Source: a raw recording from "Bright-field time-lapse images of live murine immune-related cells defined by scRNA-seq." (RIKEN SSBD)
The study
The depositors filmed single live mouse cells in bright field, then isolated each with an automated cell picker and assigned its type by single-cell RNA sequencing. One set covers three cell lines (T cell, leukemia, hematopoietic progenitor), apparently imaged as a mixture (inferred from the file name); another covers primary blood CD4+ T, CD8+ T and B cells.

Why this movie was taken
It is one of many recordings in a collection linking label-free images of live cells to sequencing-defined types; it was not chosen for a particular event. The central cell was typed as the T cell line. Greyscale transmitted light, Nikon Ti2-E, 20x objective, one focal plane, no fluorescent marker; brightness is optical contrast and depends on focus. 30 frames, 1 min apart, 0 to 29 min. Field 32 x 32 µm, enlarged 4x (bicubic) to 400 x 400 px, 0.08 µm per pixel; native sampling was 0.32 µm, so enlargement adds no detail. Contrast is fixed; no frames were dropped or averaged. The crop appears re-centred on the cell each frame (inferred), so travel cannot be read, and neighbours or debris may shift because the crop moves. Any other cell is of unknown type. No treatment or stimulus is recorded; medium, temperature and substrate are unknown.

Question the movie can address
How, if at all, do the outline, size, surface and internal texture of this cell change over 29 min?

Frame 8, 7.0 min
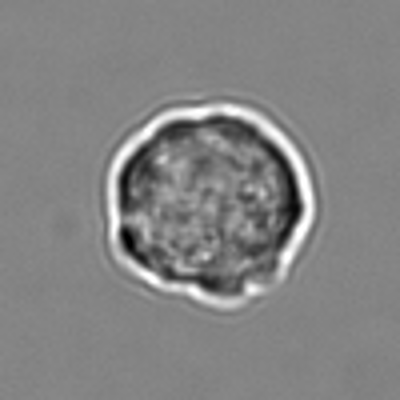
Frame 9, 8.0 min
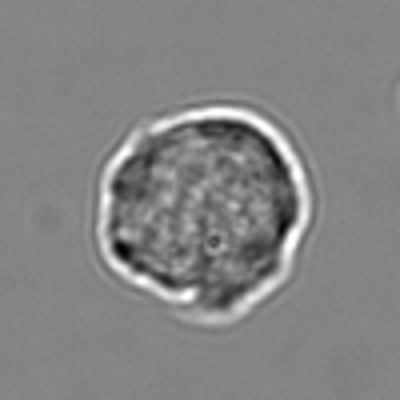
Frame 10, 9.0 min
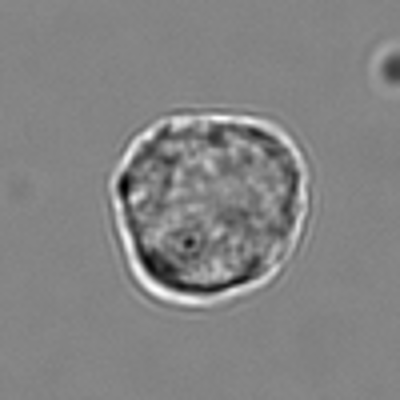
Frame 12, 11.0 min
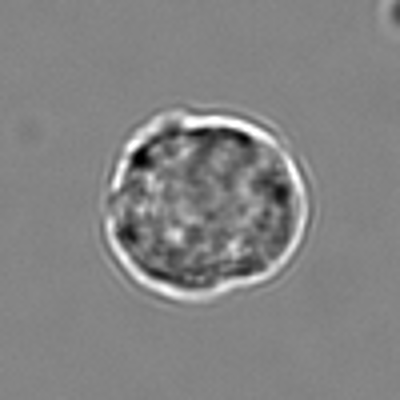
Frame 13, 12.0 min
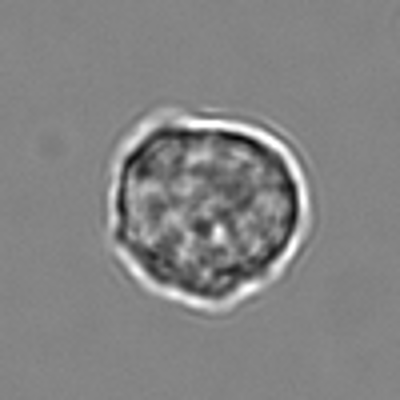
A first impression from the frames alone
The cell appears to step toward its 8-min protrusion as that protrusion disappears. Seen in frames: between 8 and 9 min the faint spot shifts about 3 µm relative to the cell, opposite to the side that carried the broad protrusion. From 9 to 11 min this spot and the dark object on the other side both shift by about 4 to 5 µm in nearly the same direction and amount (read by eye). Inference: if both are fixed, the cell translated several µm in about 3 min, roughly toward the earlier protrusion. The largest outline change in the film would then be the cell body flowing into its protrusion rather than simple retraction. The notes treat it as withdrawal because the crop hides travel. A similar but much smaller shift accompanies absorption of the 14-min bleb. Other work describes bleb-driven amoeboid steps. Rolling, fluid drift, or stage drift with dust fixed on the camera could give the same picture.

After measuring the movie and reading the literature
Cell covered its bulge while already moving
In one recorded event, a T-line cell that had been gliding across the field for minutes ended up lying over a bulge it had just put out, but simply continuing on its earlier course would have covered the bulge too, so the bulge need not have caused the movement.

The decisive test goes against the stronger reading. Moving the lobe-less body of the 8-min frame by the step it had just made covers 99% of the ground under the lobe, and 93% with the mean of the two previous steps. A cell already travelling down-right would lie over a lobe on its lower side without any flow into it.

The observation itself is real, for one event in one of four T-line cells. The crop follows the cell, so movement was measured against what lies behind it. Three objects keep a fixed layout, the dark one within one native pixel, and the background mottle, with the objects masked, gives the same shifts. In this frame the cell moved 5.7 µm between 8 and 10 min, in steps of 3.2 and 4.1 µm. The two-minute direction matches the lobe; the first step is 40-50 deg off. The ground under the lobe was empty before 8 min and stayed inside the cell at 9-12 min, so a simple withdrawal with a stationary body is excluded.

The reader saw an isolated step. It is the tail of a run of about 50 µm, up to 14.8 µm/min, which slowed by 6 min, hooked, and stopped by about 12 min. Only the 80-deg turn at 9 min is not predicted by the earlier heading, and such turns are common in this cell once it has stopped.

Across four T-line movies, the seven largest lobes were all followed by a step into their half at one setting, and six of seven at three others, with smaller cosines (0.57-0.65). They come from three cells, thresholds were chosen afterwards, and not every such lobe is retained: one was vacated within two minutes. This is a lead, not a result.

Could processing have produced it? Re-centring the crop moves the marks but not their position relative to the cell, so it could not. Enlargement adds no detail but does not create shifts of 10 native pixels. Sampling once a minute hides how the lobe and body moved between frames. Stage or sample drift could contribute if the marks are dust on the optics, which the near whole-pixel mottle shifts allow. Medium flow is also open.

Untested: cause, adhesion, and whether the lobe is a bleb. The record does not mention motility. The nearest paper opened describes cells moving into retained blebs (PMC3989058); beyond it nothing new is established here.

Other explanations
1. Passive glide or roll in medium flow, ending when the cell sticks: about 30%. For: one heading for about 9 min, peak 14.8 µm/min, then arrest, veil trailing; plain translation covers the lobe. Against: 80-deg turn at f10.
2. Stage or sample drift with marks fixed to camera or optics: about 20%. For: mottle shifts lie near whole native pixels (mean residual 0.08-0.12 px, 0.25 if random) and the spot shares that frame to 0.19 px sd in x, as sensor-fixed marks would. A still stage and dish would look the same. Against: 8_95 shows no common run and its largest step, at f10->11, is opposite; simultaneous imaging is unknown.
These shares plus crawling (50%) are whole-run accounts; the 15% for lobe-driven movement lies inside crawling.
3. Full retraction of the 8-min lobe with the body staying put: rejected; its ground stayed covered.
4. Crop jitter: rejected; positions are measured against marks, not the crop.
5. For the pooled tendency: threshold and opening radius chosen after seeing data, few cells, frames within a cell not independent, body-centroid measure biased toward lobes (the quoted cosines use the whole centroid).

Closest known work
Nearest, PMC3989058 (opened, passages): review; forward movement is often achieved by bleb stabilisation without significant retraction, and a bleb can carry cytoplasm and the centre of mass forward. Same: protrusion not withdrawn, cell ends over it. Differs: markers and in vivo germ cells there; here no marker, one event, and translation explains it. Left as new: nothing established; at most a weak size dependence in an unlabelled T line.
PMC9337749 (opened, passages): review, cell-body translocation in amoeboid movement.
PMC12994749 (opened, passages): T-cell bleb model with gel experiments; without adhesion a single bleb cycle gives minimal net displacement, so a lone bleb is an unlikely motor for 5.7 µm.
Not opened, abstracts only: PMC6391022 (cytoplasm flows into blebs); PMC11520405 (immune cells above 10 µm/min); PMC11355451 (stage relocation jitter).

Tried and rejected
All measurements against the reading:
- Preceding step predicts lobe coverage of 93-99%; coverage is not evidence of lobe-driven movement.
- First step 40-50 deg off the lobe.
- Radial-excess and farthest-point protrusion vectors: no clear link to the next whole-centroid step in this movie (cos 0.10-0.13, p about 0.25).
- All lobes pooled: cos 0.11, p 0.06; below 4 µm2 0.04; f12 lobe of 5.6 µm2 followed by cos -0.99.
- 7 of 7 at 6 µm2 depends on opening radius: 14 of 20, mean 0.32, at radius 0.92.
- Retention is not general: of the seven, 4 stay over 90% covered at two minutes, 2 partly (0.64, 0.83), and 7_64 f11 falls to 0.01.
- At radius 0.80 the smaller lobes also give a weak positive (0.13, p 0.022), against a clean size threshold. 15_96, with no large lobe, has lobe coverage ranks of 0.69-0.75, above the other cells.
- An 80-deg turn is ordinary for this cell after arrest.
Method failures: single-pair registration f4->7, replaced by multi-frame shifts. HPC movie excluded. Inscribed-centre steps not used (shared noise).

